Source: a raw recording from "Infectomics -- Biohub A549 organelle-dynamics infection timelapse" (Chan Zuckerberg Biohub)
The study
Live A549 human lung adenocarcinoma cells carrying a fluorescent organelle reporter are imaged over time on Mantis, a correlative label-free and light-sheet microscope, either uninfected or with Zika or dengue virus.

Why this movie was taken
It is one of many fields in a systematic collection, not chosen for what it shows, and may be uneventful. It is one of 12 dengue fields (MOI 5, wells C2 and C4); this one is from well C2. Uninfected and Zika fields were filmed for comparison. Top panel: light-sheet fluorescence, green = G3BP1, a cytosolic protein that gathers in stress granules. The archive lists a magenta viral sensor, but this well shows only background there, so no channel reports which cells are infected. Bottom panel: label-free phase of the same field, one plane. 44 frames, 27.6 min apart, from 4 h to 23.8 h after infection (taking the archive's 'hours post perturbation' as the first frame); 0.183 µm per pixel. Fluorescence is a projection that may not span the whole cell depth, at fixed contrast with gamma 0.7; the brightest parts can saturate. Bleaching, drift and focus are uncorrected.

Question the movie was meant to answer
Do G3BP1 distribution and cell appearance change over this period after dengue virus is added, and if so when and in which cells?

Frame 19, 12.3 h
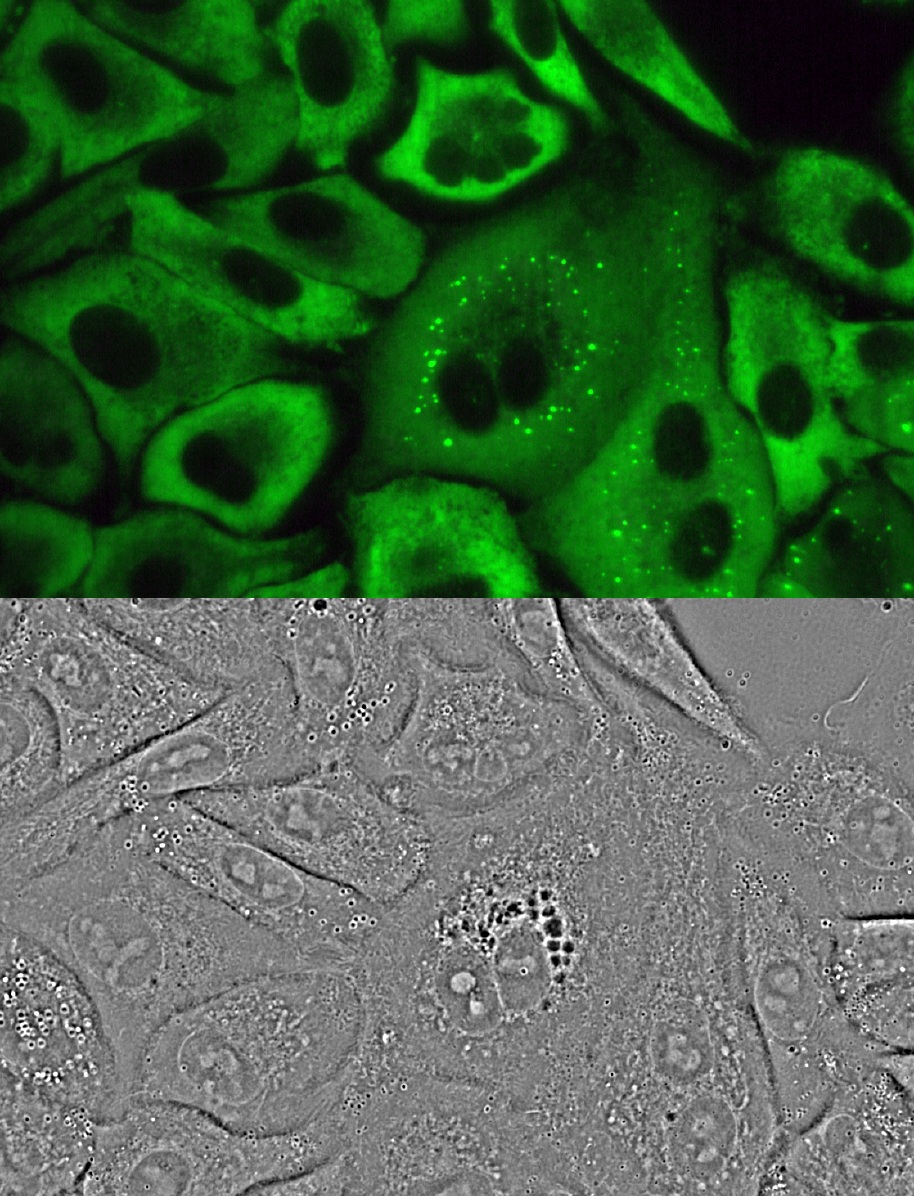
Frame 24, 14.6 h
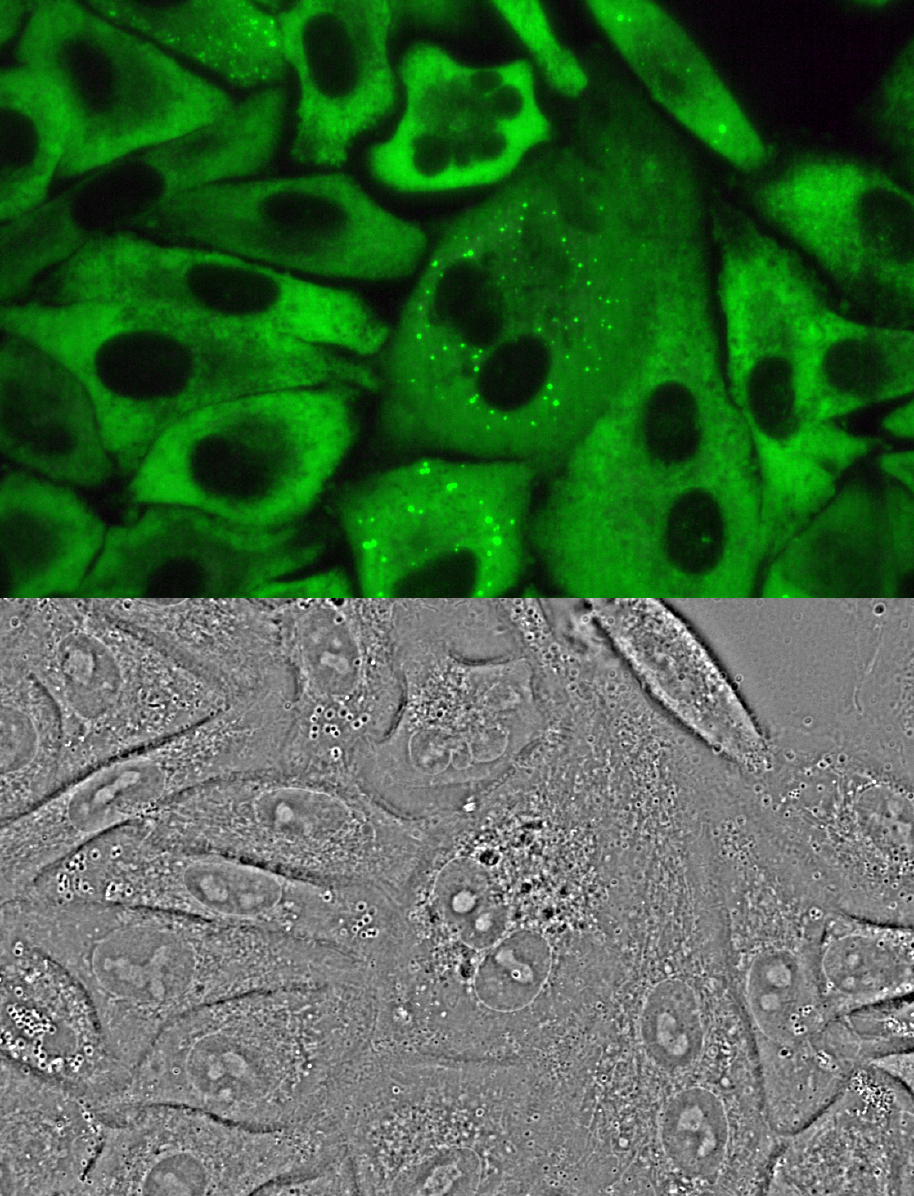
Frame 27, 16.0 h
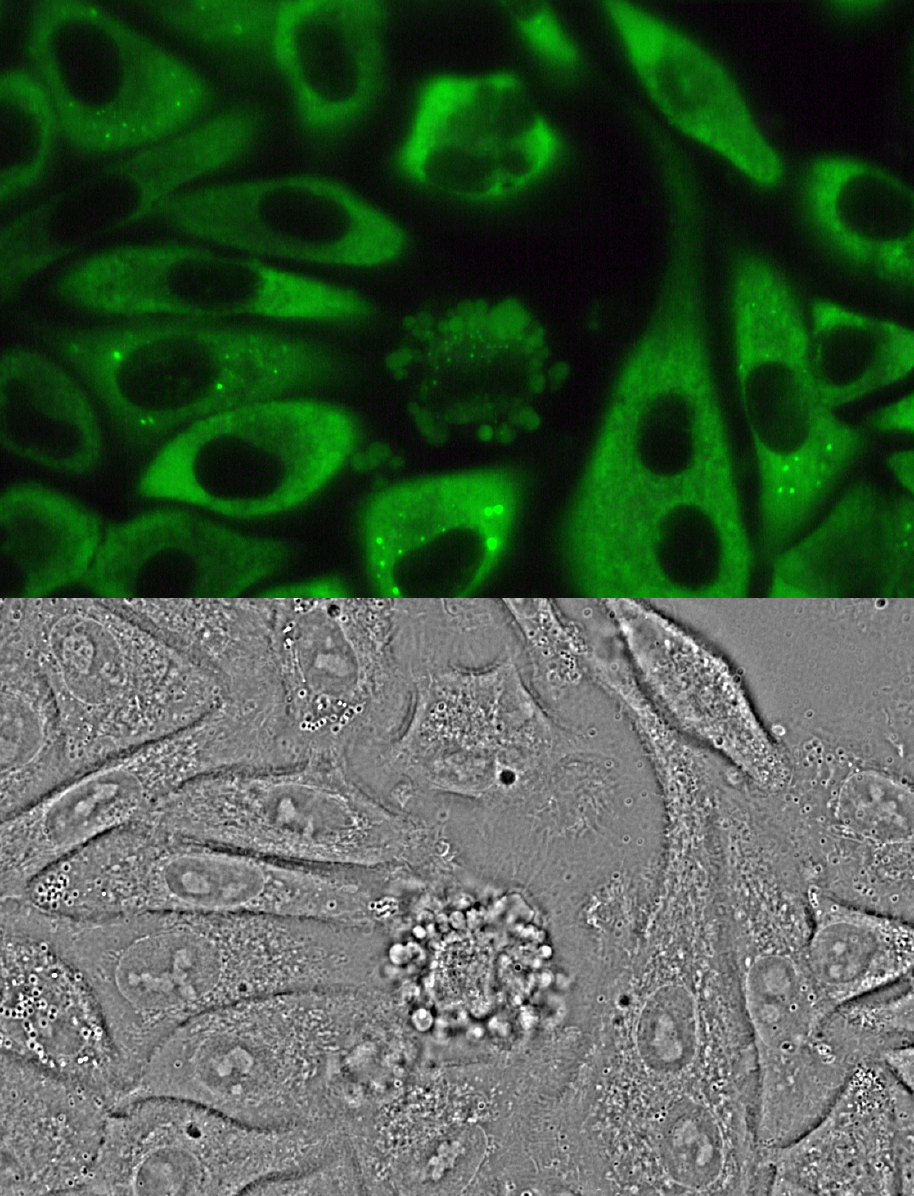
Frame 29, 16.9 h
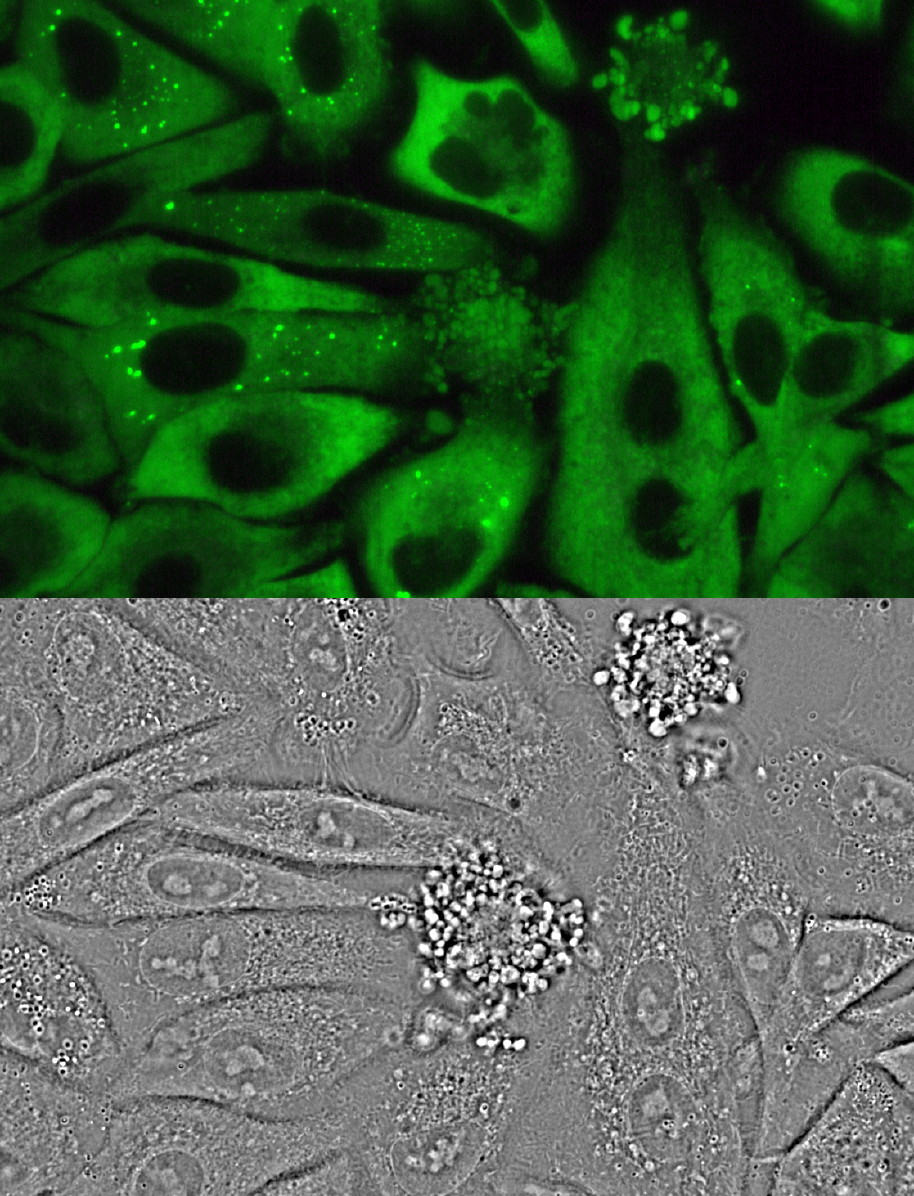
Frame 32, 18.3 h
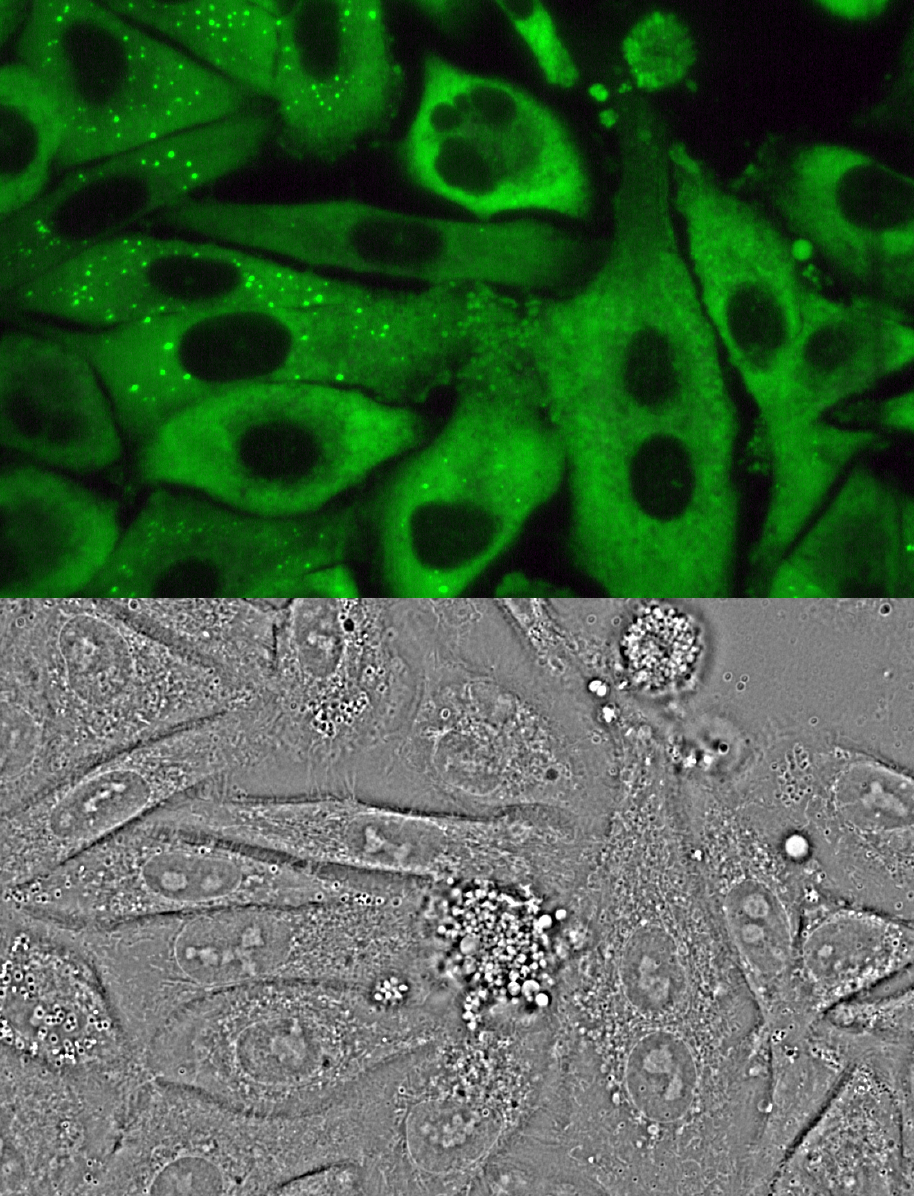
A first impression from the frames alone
Second stress-granule episodes outlast the first in all three cells where both can be compared. Seen: the binucleate cell holds granules for about 3 h the first time (10.9 to about 14 h) and at least 5 h the second (18.7 h to the end). The elongated cell has them for about 1 h (16.9-17.4 h), then at least 2.3 h (19.2-21.5 h) until it dies. The lens-shaped cell has them in one frame (17.8 h), then from 19.2 h to about 21.5 h. The notes describe recurrence but not this lengthening. Known: GADD34 feedback can restore translation after eIF2α phosphorylation. Inference: each stress bout may leave the cell less able to recover, through rising viral RNA or weaker feedback, so that transient arrest drifts toward sustained arrest. Three cells is few and the 27.6 min interval is coarse.

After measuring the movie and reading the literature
Second granule bouts often outlast first ones
In five films of dengue-treated lung cells, the second bout of G3BP1 granules was longer than the first in 10 of 13 cells that showed two, but these second bouts were not detectably longer than the single bouts of other cells, so it is not shown that one bout makes the next harder to leave.

The tests that would show a loss of recovery could not be run or came out against it. There is no readout of eIF2alpha, GADD34 or translation, no marker of infected cells in this well, and no blind scoring. The one available comparison, second bouts against the single bouts of other cells, found no detectable difference (p=0.79).

What is seen is recurrence. G3BP1 goes from diffuse to granular between frames, and in some cells the granules dissolve and return. The first reader's three cells hold: binucleate 6 then at least 12 frames, elongated 2 then 6 until death, lens-shaped 1 then 5 (2-4, 20, 39). A fourth cell opposes them: 12 frames, then granules again only in the last frame while it blebs to death (24).

Over five dengue fields in two wells, the second bout was longer in 10 of 13 cells, equal in 1 and shorter in 2; outside the main movie, in 7 of 9 (39). The clearest new case went from 2 frames to at least 5, with large granules (C4_002001, 37). The clearest counterexample went from 8 to 5 with both ends seen (C2_000000, 21). The one uninfected field opened shows no such bouts (16).

Two results pull in opposite directions. Against history dependence, several first bouts already last at least 17-19 frames, and cells with two bouts have short first ones (p=0.00025), as expected when only early-ending bouts can be followed by another. For a real lengthening, a null with equal bout lengths, death and the movie's end gives only 53-55% longer seconds, against 10 of 12 untied pairs (p 0.033-0.044). That figure includes the cells that raised the question; without those three it is 7 of 9, about p=0.14 by hand. Five pairs are weak, nine second bouts have no seen end, and the scoring was unblinded. First bouts starting later were not longer (35), but few start as late as second bouts, so time since infection is not excluded.

Could the data handling produce it? The projection may miss part of the cell, so weak short bouts may be under-counted; the lens cell's one-frame bout sits where its nucleus looks speckled, suggesting a changed plane. Gamma and fixed contrast do not give neighbours opposite states in one frame. The movie's end shortens second bouts, which works against the finding, while starting at 4 h means 'first' is only first seen.

The nearest paper opened, PMC5520719 (38), reports the opposite: prior stress limits later granule maintenance. G3BP1 puncta may also not be stress granules (34). What remains is a tendency worth a blind count in all 12 fields; cause and mechanism are untested.

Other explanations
1. History dependence (each bout weakens recovery), about 15%. For: 10 longer vs 2 shorter within cells; within-pair comparison p=0.002, though that test ignores pairing and selection. Against: no detectable difference from unpaired first bouts; C2_000 t8 goes 8 to 5 with both ends seen; t5 3 to 3 (weak); lower square cell 12 to at least 1.
2. Clock or rising viral load, about 20%. For: second bouts necessarily come later. Against: first bouts starting after frame 27 were not longer (KM median 4 vs 9 frames, 35; difference not tested). Few start as late as second bouts, and infection was not measured per cell.
3. Detection or sampling, about 10%: weak first bouts partly missed, or long bouts made of several short ones. Against the latter in one cell: binucleate counts stay 10-20 for 12 frames. C2_000 t7 dips to 1 spot within its second bout (39).
4. Focus, exposure or projection making the whole pattern, about 5%: neighbours differ in the same frame.
Separate question of identity: RNase L-dependent bodies contain G3BP1 too (PMC7008361, abstract), and paracrine granules occur in bystander cells (PMC8976915, abstract). Not resolvable here.

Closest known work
PMC5520719 (opened, 38) is the nearest paper opened: stress preconditioning raises GADD34 and/or CReP and limits maintenance of stress granules in a later stress. Same: prior stress alters a later granule response. Differs: opposite direction, drug and arsenite, no virus.
PMC8976915 (abstract only): feline calicivirus cultures induce granules in bystander cells; no paired durations stated.
PMC7008361 (abstract only): RNase L-dependent bodies, bears on identity.
From memory, not found in searches 30 and 33 and not read: Ruggieri 2012 (repeated stress-granule assembly in hepatitis C infection) and Klein 2022 (stochastic PKR/GADD34 switch). If recalled correctly, recurrence itself is known. Left as new: paired first and second durations in dengue-treated A549 cells, as a tendency in 10 of 13 cells.

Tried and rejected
Whole-field spot counts failed because cytoplasmic texture swamped granules (10); replaced by nucleus tracks and a stricter threshold (17, 18, 23). Tracks 2 and 11 of C4_002001 ran over dying cells (28): track 2's second bout was cut to 32-38, track 11 dropped. First simulation (35) lacked death; redone (39). Weak pairs kept and flagged: C2_000 t5, C2_1001 t13, C4_2001 t19, C4_1001 t25, lower square cell. My earlier draft said 7 of 8 pairs outside the discovery cells; that is outside the main movie. Outside the three cells alone it is 7 of 9 untied. It also gave selection too much weight as an explanation of the direction.
Not run: blind scoring, the other 7 dengue fields, Zika, onset-matched comparison, threshold checks for the C4 pairs, registration of C2 fields for overlap (they look different by eye), relation to the C4 viral sensor. Not possible here: GADD34, PKR, eIF2alpha or translation readouts.

